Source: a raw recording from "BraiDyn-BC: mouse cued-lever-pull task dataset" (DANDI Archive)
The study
Wide-field calcium imaging of the mouse dorsal cortex across 15 sessions of learning a tone-cued lever pull for water, with added rest and sensory-stimulation sessions. The collection was made to relate cortex-wide activity to movement and to behavioural change. This is one recording of many, not chosen for what it shows.

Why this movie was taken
It is from a sensory session after training ended. The mouse is anaesthetised and head-fixed (male VG1-GC#117, VGluT1-Cre::Ai162, 217 days old), with GCaMP6s in excitatory neurons, imaged through the intact skull; the signal is population activity, not single cells. Left panel: blue-excited fluorescence, fixed contrast. Right panel: blue minus violet dF/F, which reduces blood-flow signals (some remain on vessels), against each pixel's 25th percentile in this clip, from -3.0% (black) to +26.1% (white). Olfactory bulbs top, visual cortex bottom, left hemisphere left. 199 frames, 0 to 59.4 s, each averaging 9 raw frames (about 0.3 s), so faster changes are blurred. Motion-corrected by the authors; no bleaching correction stated. Spatial scale not recorded. Stimuli: white noise 3.8-4.8 and 31.5-32.5 s; right whisker pad 14.3-15.3 and 42.4-43.4 s; flashing light to left eye 22.7-23.7 and 53.2-54.2 s.

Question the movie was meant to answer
Does cortical activity change with each stimulus, where and when, and what activity occurs outside the stimuli?

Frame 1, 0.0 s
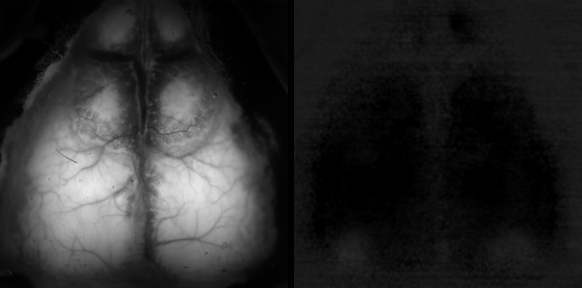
The dorsal cortex begins in a quiet phase, with little calcium in its excitatory neurons. Across most of both hemispheres dF/F lies below each pixel's own 25th percentile, darker than the tissue-free surround, which sits near zero. Under anaesthesia, cortical networks are known to alternate between silent down states, when pyramidal cells are hyperpolarised and rarely fire, and up states of shared firing; this frame probably catches a down state, though a single frame cannot show the alternation. Only a faint patch at the back of each hemisphere, roughly over visual cortex, sits slightly higher, perhaps residual or weak local activity.

The raw fluorescence shows the anatomy: olfactory bulbs in front, then frontal and motor cortex, somatosensory cortex, and visual cortex at the back, with the hemispheres split by the midline sinus and crossed by light-absorbing vessels. When excitatory neurons fire, calcium enters and GCaMP6s brightens, then decays over about a second, so the signal pools and outlasts spiking in cell bodies and neuropil.

The stimuli will test whether thalamic input still drives cortex: sound toward lateral auditory areas, right whiskers toward left barrel cortex, left-eye light mainly toward right visual cortex. None has yet been given, so this state is spontaneous.

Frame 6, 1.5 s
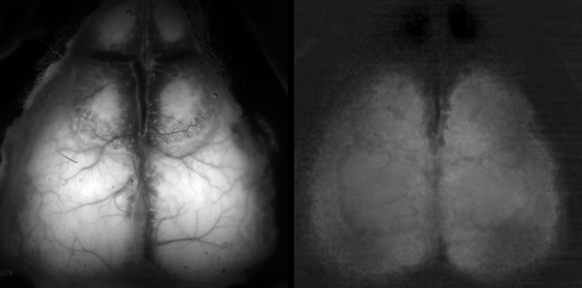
The cortex leaves its silent phase and enters a shared active state, without any stimulus. Excitatory neurons stay quiet until about 0.6 s; at 0.9 s calcium first rises in a broad patch of the right hemisphere, around medial somatosensory-parietal cortex. By 1.2 s both hemispheres are active, and by 1.5 s the rise spans frontal to posterior cortex, steepening as it spreads. This supports the down-state reading: probably a few neurons fired first and recurrent excitation recruited their neighbours, with callosal and perhaps thalamic input engaging the other side. At 0.3 s per frame, a travelling wave cannot be separated from near-simultaneous recruitment at slightly different rates.

Recruitment is uneven: right posterolateral cortex, roughly visual, lags. The faint posterior patches weakened before the onset, so they may have been residual calcium from earlier activity. The olfactory bulbs do not join and stay below baseline, which argues against a global change in illumination.

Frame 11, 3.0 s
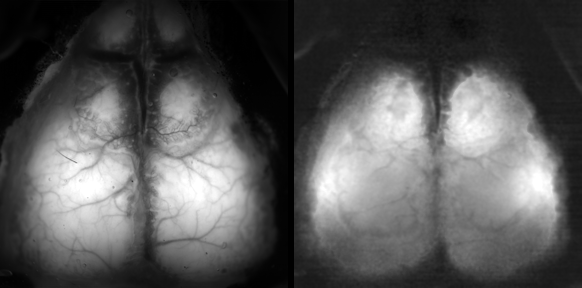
The shared active state resolves into bilateral hot spots. From about 2.1 s, excitatory neurons in frontal-motor cortex and at the lateral margin, roughly lateral somatosensory and auditory cortex, pull ahead, and calcium there climbs through 3.0 s. Medial parietal cortex, where the rise began, instead dips by about a fifth until 2.4 s, then climbs past its earlier level by 3.0 s. Posterior, roughly visual, cortex pauses too and stays weakest. Because GCaMP6s sums recent spikes, the continued climb implies sustained or repeated firing in the frontal and lateral populations, while medial and posterior cortex fire in two bouts.

The near mirror symmetry suggests coupling between hemispheres, probably through the callosum or common thalamic drive; recurrent and long-range frontal-lateral connections may sustain the activity. Blood-flow residue is unlikely to explain such broad patches, which are not confined to vessels.

All this precedes the white noise at 3.8 s, so lateral cortex is already strongly active, and any sound response must be judged against that.

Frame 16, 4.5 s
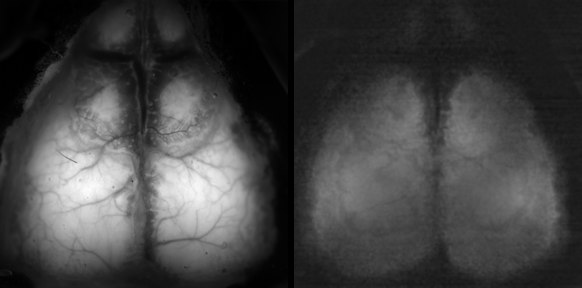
The cortex is leaving its active state, and the decline begins before the white noise at 3.8 s. Lateral populations give way first: calcium at the left margin is already falling by 3.3 s and at the right by 3.6 s, while medial frontal cortex fades more gradually. Posterior cortex instead gains by about half or more between 3.0 and 3.6 s, so activity moves backward and regional differences shrink. Then calcium drops in both hemispheres, leaving a dim, fairly even signal by 4.5 s. Firing has probably fallen sharply, with the remaining signal partly calcium clearance and slow GCaMP6s decay. In other work, up states end through activity-dependent potassium currents, synaptic depression and inhibition; these frames cannot separate them.

No auditory rise appears after sound onset: lateral cortex keeps falling. A weak response could be hidden by the decay or lie beyond the lateral edge of view, and post-active refractoriness may blunt it. The sound could have hastened the decline, but did not start it.

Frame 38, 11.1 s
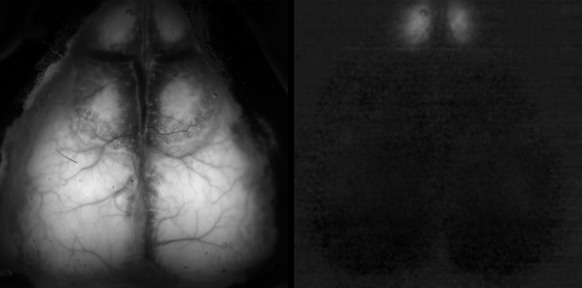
The cortex enters a second shared active state, then falls silent, so the alternation suspected at the start is now visible. It restarts before reaching a down state: calcium bottoms at about 7% at 4.8 s and rises from 5.1 s along the midline, from medial frontal through parietal cortex, while the lateral margins still fall. Frontal-motor and lateral somatosensory populations peak near 6.0-6.3 s. Most areas ease by 7.2 s, then fire a second, smaller burst at 7.8 s, when the left lateral margin and frontal cortex are strongest. Several regional bursts thus make up one active period. The signal then collapses, with faint frontal and lateral remnants at 9.9 s and a down-state-like level at 11.1 s.

The rise starts about 1.3 s after white noise onset, but medially rather than in lateral auditory cortex, and a similar spontaneous episode preceded it, so it cannot be attributed to sound.

The olfactory bulbs follow their own course: their signal builds from about 5 s, the right stronger from 6.6 s until the left overtakes near 8.7 s, and persists while cortex is silent. Mitral and tufted cells, which express VGluT1, are probably firing, perhaps driven by breathing or odour, though residual blood-flow signal could contribute.

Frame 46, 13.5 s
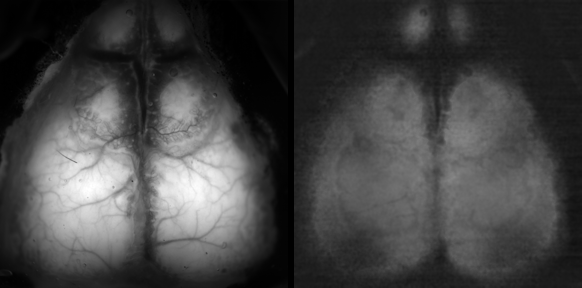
The cortex stays silent until 12.6 s, then ignites into a third shared active state, again without a stimulus: the whiskers are not touched until 14.3 s. During the silence, calcium in excitatory neurons sinks a little further, consistent with almost no firing and slow clearance of what remained. At 12.9 s a faint lift appears in medial parietal cortex of both hemispheres, slightly larger on the right. By 13.2 s both hemispheres are active, including medial frontal cortex, and by 13.5 s the lateral margins have joined while posterolateral, roughly visual, cortex lags on both sides. This repeats the medial, right-leaning start of the first episode, so medial networks may be readily recruited. Recovery from adaptation during the pause probably lets a little spontaneous input trigger recurrent excitation.

The olfactory bulbs, the right more than the left, have been fading since before the ignition and change little through it, further evidence that they are not simply following the cortical cycle. Any whisker response must now be judged against a rising cortex.

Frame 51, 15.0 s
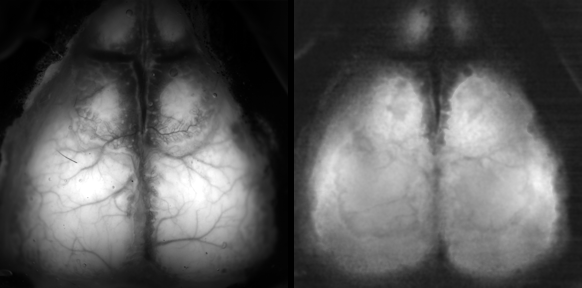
The third active state deepens in two steps, and the right-whisker stimulus (14.3-15.3 s) falls between them. Until 14.1 s, calcium climbs in frontal-motor and lateral populations, and lagging posterolateral cortex is recruited. Around 14.4 s medial parietal cortex dips about equally on both sides while anterolateral frontal and posterolateral cortex keep rising. Then excitatory neurons across both hemispheres gain calcium again, peaking at 15.0 s in medial frontal cortex and at the lateral margins.

The second step follows whisker onset, so thalamic input may have added to the firing, but it is nearly symmetric and has no clear focus in left barrel cortex. The strongest lateral patch is on the right, the same side as the touched whiskers, and was already emerging at 13.8 s. The first, unstimulated episode also dipped medially before climbing again, so recurrent activity alone could explain this. A small barrel response could be masked by it.

The bulbs change little, again uncoupled from the cortical surge.

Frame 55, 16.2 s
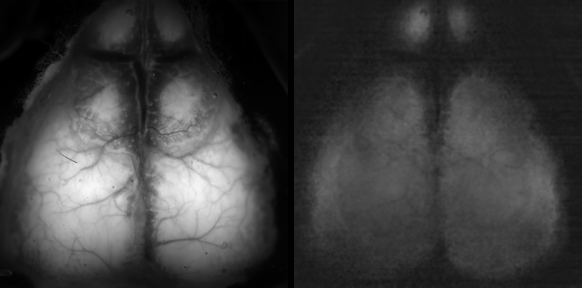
The cortex shuts down its third active state, almost together in both hemispheres. Frontal-motor and right lateral populations peak near 15.0 s and are already easing by 15.3 s, while medial parietal and posterior cortex hold or gain slightly, so regional differences shrink as they did when the first episode ended. Calcium then falls everywhere within about 0.9 s, leaving faint frontal and lateral remnants at 16.2 s. So fast and broad a fall suggests that most excitatory neurons stopped firing at nearly the same time, with the remaining signal set largely by calcium clearance and GCaMP6s decay. In other work, up states often end more synchronously than they begin, perhaps through shared inhibition or thalamic withdrawal.

The main fall follows whisker offset at 15.3 s, but the hot spots weaken slightly earlier and the unstimulated episode ended similarly, so offset need not be the cause. Left barrel cortex retains no distinct focus.

The bulbs stay bright, especially the left, so their activity outlasts the cortical shutdown.

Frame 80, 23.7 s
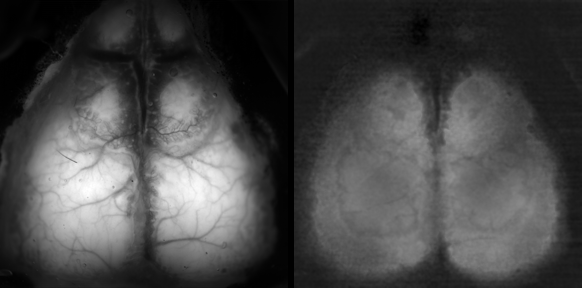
The cortex passes through a fourth active state, then enters a fifth during the left-eye flashes (22.7-23.7 s), and this one starts where the stimulus predicts. After silence at 17.4 s, the fourth begins at 18.3 s in anterolateral frontal cortex of both hemispheres, reaches posterior cortex by about 19.2 s, and has collapsed by 21.3 s. This front-first recruitment weakens my suggestion that medial networks generally lead: the initiating site probably varies.

At 22.5 s the cortex is deeply silent. At 22.8 s excitatory neurons in right visual cortex, contralateral to the flashed eye, show the first faint lift; at 23.1 s right visual calcium has jumped by nearly 6%, against about 3% on the left and less in frontal cortex. By 23.7 s both hemispheres are active, with the right visual lead persisting. No earlier onset began there. Retinal input through the thalamus probably excited right visual cortex and ignited the recovered network, since sensory stimuli can evoke up states (PMC4712264). Spontaneous waves from visual cortex also occur in anaesthetised mice (PMC5401891), so coincidence remains possible.

The bulbs fade gradually, the left falling below baseline, largely apart from this cycle.

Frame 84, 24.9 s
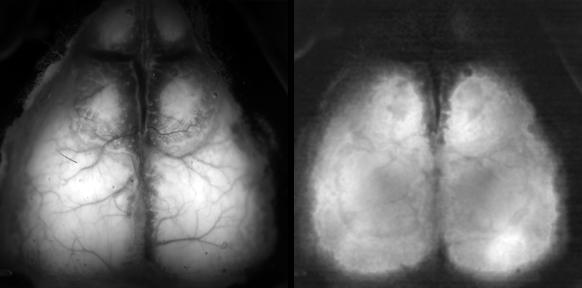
Right visual cortex, which ignited this active state during the light, keeps its lead and sharpens into a focus. Its excitatory neurons hold more calcium than left visual cortex at every frame from 23.1 s. As the shared activity levels off there around 24.3 s, a compact posterolateral patch stands out, grows steeply at 24.6 s, and by 24.9 s exceeds the frontal hot spots and begins to reach the display ceiling. Left visual cortex rises too, but later and less. In earlier episodes posterior cortex lagged, so retinal input through the thalamus probably contributed.

This growth continues more than a second after the light ended. The early response is prompt, but its later amplification probably comes from recurrent excitation within the up state, delayed or offset firing, and slow GCaMP6s summation; a spontaneous asymmetric burst remains possible.

Meanwhile frontal-motor and left lateral somatosensory populations climb steadily while medial parietal cortex stays weaker, the familiar spontaneous pattern, so visual drive adds to it rather than replacing it.

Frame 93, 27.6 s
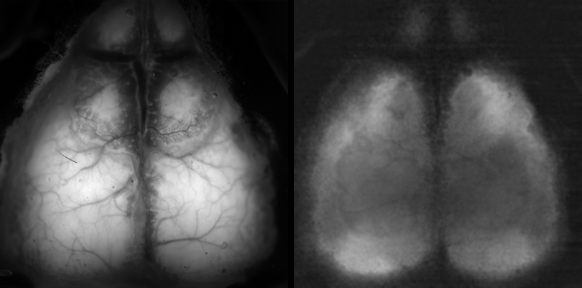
The right visual focus grows into the strongest activity so far, then the fifth active state breaks up region by region. Excitatory neurons there gain calcium until about 25.8 s, but the core sits at the display ceiling from 25.2 s, so its true peak is hidden. By then left posterolateral and medial parietal cortex have also filled in, while anterolateral frontal cortex dims. Activity has thus shifted backward, perhaps through recurrent, callosal or shared thalamic input. The right-sided lead still favours a contribution from the left-eye light, but growth 2 s after it ended points to amplification within cortex.

Calcium then falls broadly by 26.4 s, right somatosensory-parietal cortex quieting ahead of the left. Two regions fire again against this fall: anterolateral frontal cortex climbs from 25.8 s to a second peak at 26.7-27.3 s, and visual cortex rebounds at 27.6 s, more on the left than the right. Slow decay cannot produce these rises. Unlike the third episode, this shutdown is not shared evenly.

Both bulbs brighten slowly from about 25 s and stay raised as cortex falls.

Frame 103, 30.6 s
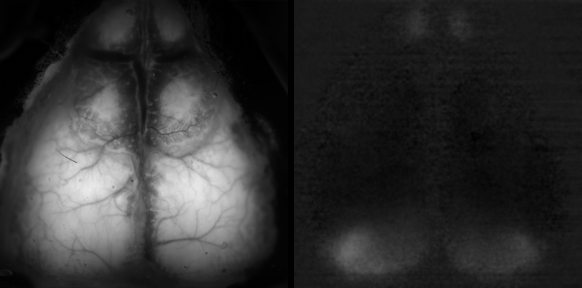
Most of the cortex completes its shutdown, but visual cortex in both hemispheres keeps a local rhythm of its own. Calcium in frontal-motor and lateral populations drains steadily to a down-state level by about 29.7 s, consistent with firing having stopped. Posterior populations also fall until 29.4 s, leaving a left posterolateral focus and a weaker right one. Both then regain calcium at 29.7-30.0 s, spreading toward the midline, before dimming by 30.6 s. Slow GCaMP6s decay cannot produce a rise, so excitatory neurons there probably fired a small burst without recruiting the rest of cortex.

The burst is bilateral, stronger on the left, and about 6 s after the light ended, so it looks spontaneous, perhaps through shared thalamic or callosal coupling; residual blood-flow signal could contribute. It also makes local activity a plausible source of the faint posterior patches at the start.

The bulbs stay active with small fluctuations. Because lateral cortex is now quiet, the next white noise at 31.5 s may offer a cleaner test than the first.

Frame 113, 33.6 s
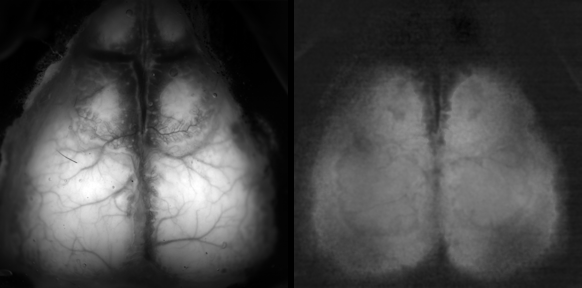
The cortex stays almost silent through the second white noise (31.5-32.5 s), then enters a sixth shared active state as it ends. The posterior visual foci fade during the sound. In the first frame of sound a small focus, under 2%, appears at the left lateral margin, near auditory or lateral somatosensory cortex, and is gone by 32.1 s. Its timing and place suit a brief auditory response, but it is one-sided and had no counterpart at the first sound, so it remains a weak candidate.

At 32.4-32.7 s faint lifts appear in medial somatosensory-parietal cortex, first left, then stronger on the right; by 33.0 s both hemispheres are rising. By 33.6 s frontal-motor and lateral populations have joined, with right posterolateral and left anterolateral cortex lagging. This repeats the unstimulated medial-first onset. It begins about 1 s after sound onset, roughly as the second state did after the first sound; delayed arousal or thalamic input could contribute, but spontaneous ignition is the simpler explanation.

The bulbs fade by 32.7 s, and the right falls below baseline as cortex ignites. Because they had also faded before the onsets near 13 and 23 s, "uncoupled" may be too strong: a loose inverse relation, or residual blood-flow signal, is possible.

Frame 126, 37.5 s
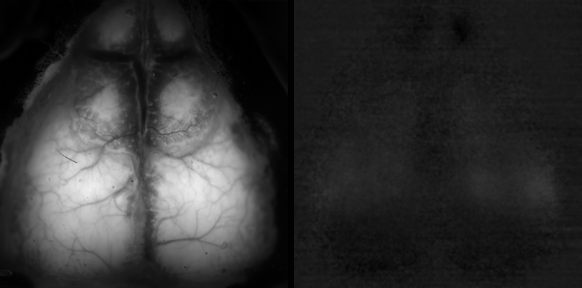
The cortex completes its sixth active state without any stimulus in this interval, and visual cortex takes little part. Excitatory neurons in frontal-motor and lateral cortex gain calcium through 34.8 s, when the right lateral patch nears the display ceiling. By 35.4 s these areas have eased while more medial somatosensory-parietal foci stand out on both sides, stronger on the right, so activity shifts inward before the shutdown, probably through recurrent and callosal connections. Calcium then falls broadly by 36.3 s, leaving faint right parietal and lateral remnants at 37.5 s, either slow GCaMP6s decay or weak residual firing.

The lateral peak comes over 2 s after the white noise ended and resembles the unstimulated first episode, so it is poor evidence for an auditory response. Weak posterior recruitment strengthens the case that left-eye light contributed to the earlier right visual focus.

The right bulb is nearer baseline at the cortical peak and darker again as cortex silences, which weakens the inverse relation I suggested.

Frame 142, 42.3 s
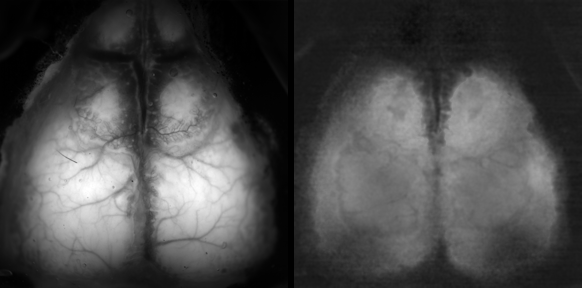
The cortex rests in a down state for over 2 s, then ignites into a seventh shared active state before the second right-whisker stimulus (42.4 s). The last parietal and lateral remnants fade between 38.4 and 39.0 s, and calcium in most excitatory neurons sinks further through 40.8 s, as expected if firing has nearly stopped. Only left visual cortex interrupts this, with a faint lift of about 1% at 39.9-40.2 s that recruits nothing else.

This onset starts from the side. At 41.1 s a faint lift appears at the right lateral margin, roughly lateral somatosensory or auditory cortex; by 41.4 s it is a clear focus, joined by an anterolateral band in both hemispheres, while medial and posterior cortex stays dark. By 42.3 s activity spans both hemispheres, strongest in frontal-motor cortex, with posterolateral cortex lagging, especially on the right. Lateral populations can therefore lead too, probably wherever local excitability recovers first, with recurrent and callosal excitation spreading the activity. As before, any whisker response must emerge from an already active cortex.

Both bulbs darken during the silence and partly recover by 42.3 s, further weakening the inverse relation.

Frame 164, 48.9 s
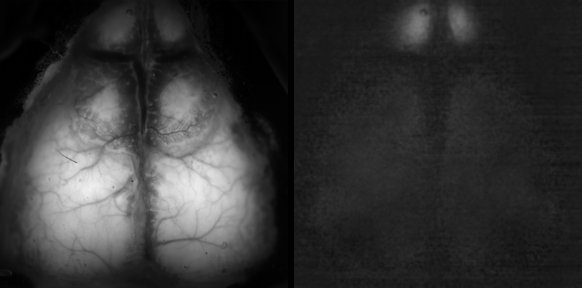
The cortex completes its seventh active state around the second right-whisker stimulus (42.4-43.4 s), then runs through an eighth with no stimulus. By 43.5 s medial frontal cortex and both lateral margins have gained much calcium. At 42.6 s, just after touch began, left somatosensory and lateral cortex gains nearly twice as much as the right, the largest such left-sided gain so far. That fits input from the right whiskers, but the right margin had ignited first and may already have been adapting, the gain is broad rather than a barrel focus, the first touch produced nothing similar, and a nearly comparable left-sided gain occurred at 24.6 s without touch. It remains a weak candidate.

Calcium falls broadly by 44.4 s. Before it reaches a down state, anterolateral frontal cortex reignites on both sides from about 45.3 s while medial and posterior areas still decline. Activity reaches posterior cortex by 46.2 s, the front-first pattern of the fourth episode, peaks near 46.8 s, and has collapsed to near silence by 48.9 s.

Both bulbs brighten steadily from 45.6 s and are strongest once cortex is silent. Their mitral and tufted cells probably fire independently, though delayed blood-flow residue could contribute.

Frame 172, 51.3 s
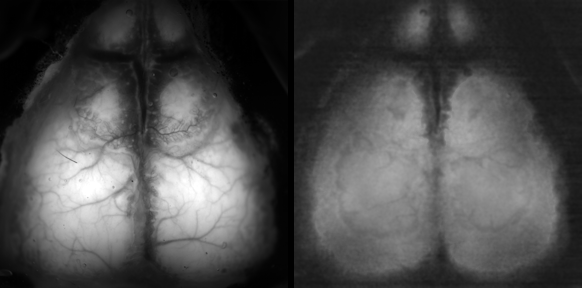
The cortex rests in a down state for about another 1.5 s, then ignites into a ninth shared active state, well before the second left-eye flashes (53.2 s). Calcium in excitatory neurons sinks further through 50.1 s, as clearance continues with little firing. At 50.4 s a very faint lift appears in medial somatosensory-parietal cortex, slightly clearer on the left; by 50.7 s both hemispheres are rising, and by 51.3 s the signal is stronger and unusually even. This probably is another medial-first onset, with recurrent and callosal excitation rapidly recruiting the rest.

Posterior, roughly visual, cortex joins promptly this time, while anterolateral cortex lags. Early posterior recruitment alone therefore needs no light. But here both visual areas rise together, after the medial lift, whereas at 23.1 s right visual cortex came first and rose more than the left, so that asymmetry still favours visual drive. The coming flashes may again meet an active cortex.

The bulbs dim somewhat but stay well above baseline through the ignition, so they need not be quiet when cortex activates.

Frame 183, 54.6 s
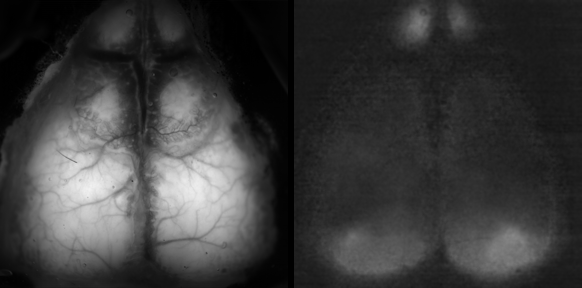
The second left-eye flashes (53.2-54.2 s) produce the clearest sensory response so far: excitatory neurons in visual cortex gain calcium while the rest of cortex falls silent. The ninth active state peaks near 52.2 s in frontal-motor cortex, then declines before the light, with a left somatosensory patch fading last. The flashes therefore met a cortex shutting down.

At 53.4 s right visual cortex alone starts to rise; at 53.7 s it has jumped by about 4%, with a compact focus, and the left has gained about a third as much laterally. By 54.6 s the right still leads. This repeats the prompt, right-first rise of the first flashes, and no other moment so far shows as large a right-over-left visual gain. Contralateral retinal input through the thalamus probably drives it, while callosal spread, ipsilateral input or stray light to the other eye could explain the left side. Growth after light-off argues against light leakage.

Two cautions remain. A weak focus at the same right posterolateral spot, with a left partner, was already present in the ninth state before the light, and spontaneous posterior bursts occur, as near 30 s, though that one favoured the left.

The bulbs stay active throughout.

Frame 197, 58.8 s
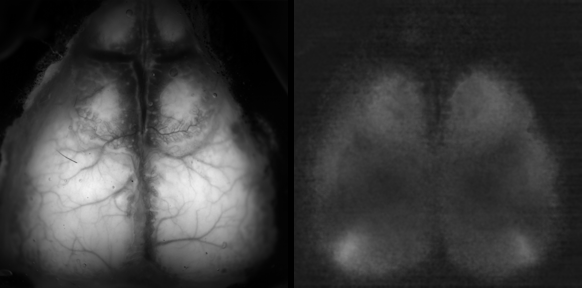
Visual cortex keeps firing alone for about 4 s after the light, then a tenth shared active state begins. Excitatory neurons in right visual cortex gain calcium through 55.5 s, when a left posterolateral focus also intensifies, and both stay strong at 56.1 s while the rest of cortex sinks into a down state. By 57.3 s both foci have contracted laterally and the right has lost its lead. The late right peak, over 2 s after light onset, also followed the first flashes, strengthening the case for a visual response prolonged by recurrent circuits, with callosal input probably engaging the left.

At 57.9 s both visual areas regain calcium toward the midline, more on the left. This comes 4.7 s after light onset; after the first flashes a left-favouring visual rise came at 27.6 s, 4.9 s after onset. That match suggests a late visual rebound, though two trials cannot settle it.

At 58.5 s anterolateral frontal cortex lifts on both sides while visual cortex falls, and by 58.8 s frontal-motor and lateral populations lead with parietal cortex lagging, arguing against simple spread from visual cortex. The bulbs began fading before this ignition, so it did not cause their decline.

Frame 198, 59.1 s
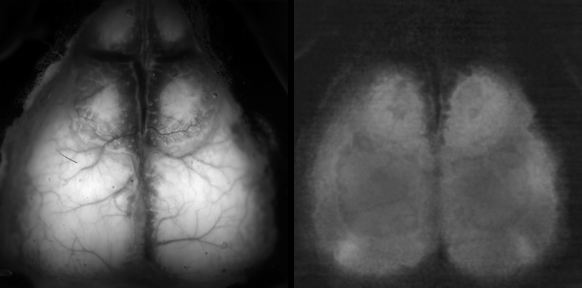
The tenth active state becomes cortex-wide within one frame, about 5 s after the last light. Excitatory neurons in frontal-motor cortex and along both lateral margins, slightly more strongly on the right, gain calcium. Somatosensory-parietal cortex, nearly silent at 58.8 s, now rises by a similar amount. Its centres still lag in level on both sides, so this area is probably recruited later rather than excluded, through recurrent, callosal or shared thalamic input.

Visual cortex behaves differently. Its left and right posterolateral foci gain only about 1%, against about 4% in posterior cortex nearer the midline, which fills in around them. After several seconds of nearly continuous activity, neurons in these foci may be adapted or their synapses depressed, adding little to the shared state. This again argues against simple outward spread from visual cortex, although an early contribution cannot be excluded.

The bulbs stay near baseline and do not join.

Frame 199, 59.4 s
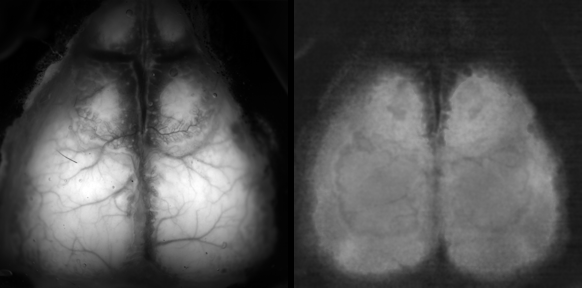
The tenth active state evens out as the lagging areas catch up. Excitatory neurons in somatosensory-parietal cortex gain calcium on both sides, about as much as frontal-motor cortex does, so their dark centres nearly fill in. This supports late recruitment rather than exclusion, probably through recurrent, callosal or shared thalamic input. Medial frontal cortex and the right lateral margin remain strongest.

The posterolateral visual foci again gain only 1-2%, less than their neighbours, and now hardly stand out. That fits adapted neurons or depressed synapses, though firing that merely balances calcium clearance would look similar. The bulbs stay near baseline.

The clip ends with this state still building. Across it, spontaneous shared activity dominates; right visual cortex, rising within about 0.4 s of each left-eye light and outlasting it, gives the only repeated, anatomically expected candidate response. Sound and whisker responses were not firmly resolved, which does not show they were absent, given two trials each and the large ongoing activity.

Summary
The anaesthetised cortex alternates between down states, when most excitatory neurons fall nearly silent and GCaMP6s signal drains, and active states in which both hemispheres gain calcium together. Ten active states begin in 59.4 s, near 0.9, 5.1, 12.9, 18.3, 23.1, 32.7, 41.1, 45.3, 50.4 and 58.5 s; the last is still building at the end. Recurrent, callosal and thalamic excitation probably recruits each one, and adaptation, synaptic depression or inhibition probably ends it, but the movie cannot separate these mechanisms.

Recruitment varies. Medial parietal cortex often leads (0.9, 12.9, 32.7, 50.4 s), anterolateral frontal cortex at others (18.3, 45.3, 58.5 s), right lateral cortex once (41.1 s), and right visual cortex once, during light (23.1 s). Frontal-motor and lateral populations usually become strongest, and posterior cortex often lags. Shutdown is usually broad and quick, as at 15.3-16.2 s.

Visual cortex sometimes separates from this cycle, staying active while the rest quiets (27.6-30.6 and 53.7-58.2 s). The olfactory bulbs follow a slower course and can be bright during cortical silence (48.9 s).

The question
The movie answers this partly. Activity outside the stimuli is clear: large bilateral active states arise without one (0.9-3.0, 12.9-13.5, 45.3-46.8 s). Left-eye light gives the only repeated candidate response, in right visual cortex. It rises first and most there within about 0.4 s of light onset, at 22.8-23.1 s out of silence, where it also begins a shared active state, and at 53.4-53.7 s while other cortex falls silent. These are the largest right-over-left visual gains in the clip. The response grows for over 2 s, to 25.5-25.8 and 55.5 s, with left visual cortex joining. White noise gave no sustained auditory focus: only a small, brief left lateral lift at 31.5 s, absent at the first sound. Whisker touch (14.3, 42.4 s) produced no distinct left barrel focus; left somatosensory cortex gained more than the right at 42.6 s, but not at the first touch, and both trials met rising active states. With two trials each and 0.3 s frames, small or brief responses could be missed.

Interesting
1. Visual cortex outlasts the light. The right-sided peak comes 2-3 s after light onset, then a left-favouring rise at 4.9 and 4.7 s (27.6, 57.9 s); another burst followed only the first light (29.7-30.0 s). This could be a slow recurrent and callosal response, or spontaneous posterior bursts. Confidence that the early response is visual is fairly high; for the late phases it is low to moderate. Many randomly timed flashes, no-light trials and callosal silencing would test it.

2. Active states start in different places. The initiating site may be wherever excitability recovers first, or where thalamic input arrives, as the light-time onset in right visual cortex suggests. Slow waves in other anaesthetised mice also have several origins (PMC5401891). I am fairly confident that the sites vary, but not about the cause. Full-rate imaging of many onsets, with thalamic recordings or local silencing, could distinguish these.

3. The bulbs rise and fall over several seconds, largely apart from cortex, sometimes unequally (left stronger at 16.2 s, right higher by 23.7 s). Breathing, odour or alternating nostril airflow could drive mitral and tufted cells; residual blood flow could also contribute. The separation is fairly secure, its origin is not. Separate nostril airflow recordings, bulb electrophysiology and a calcium-insensitive fluorophore would test it.

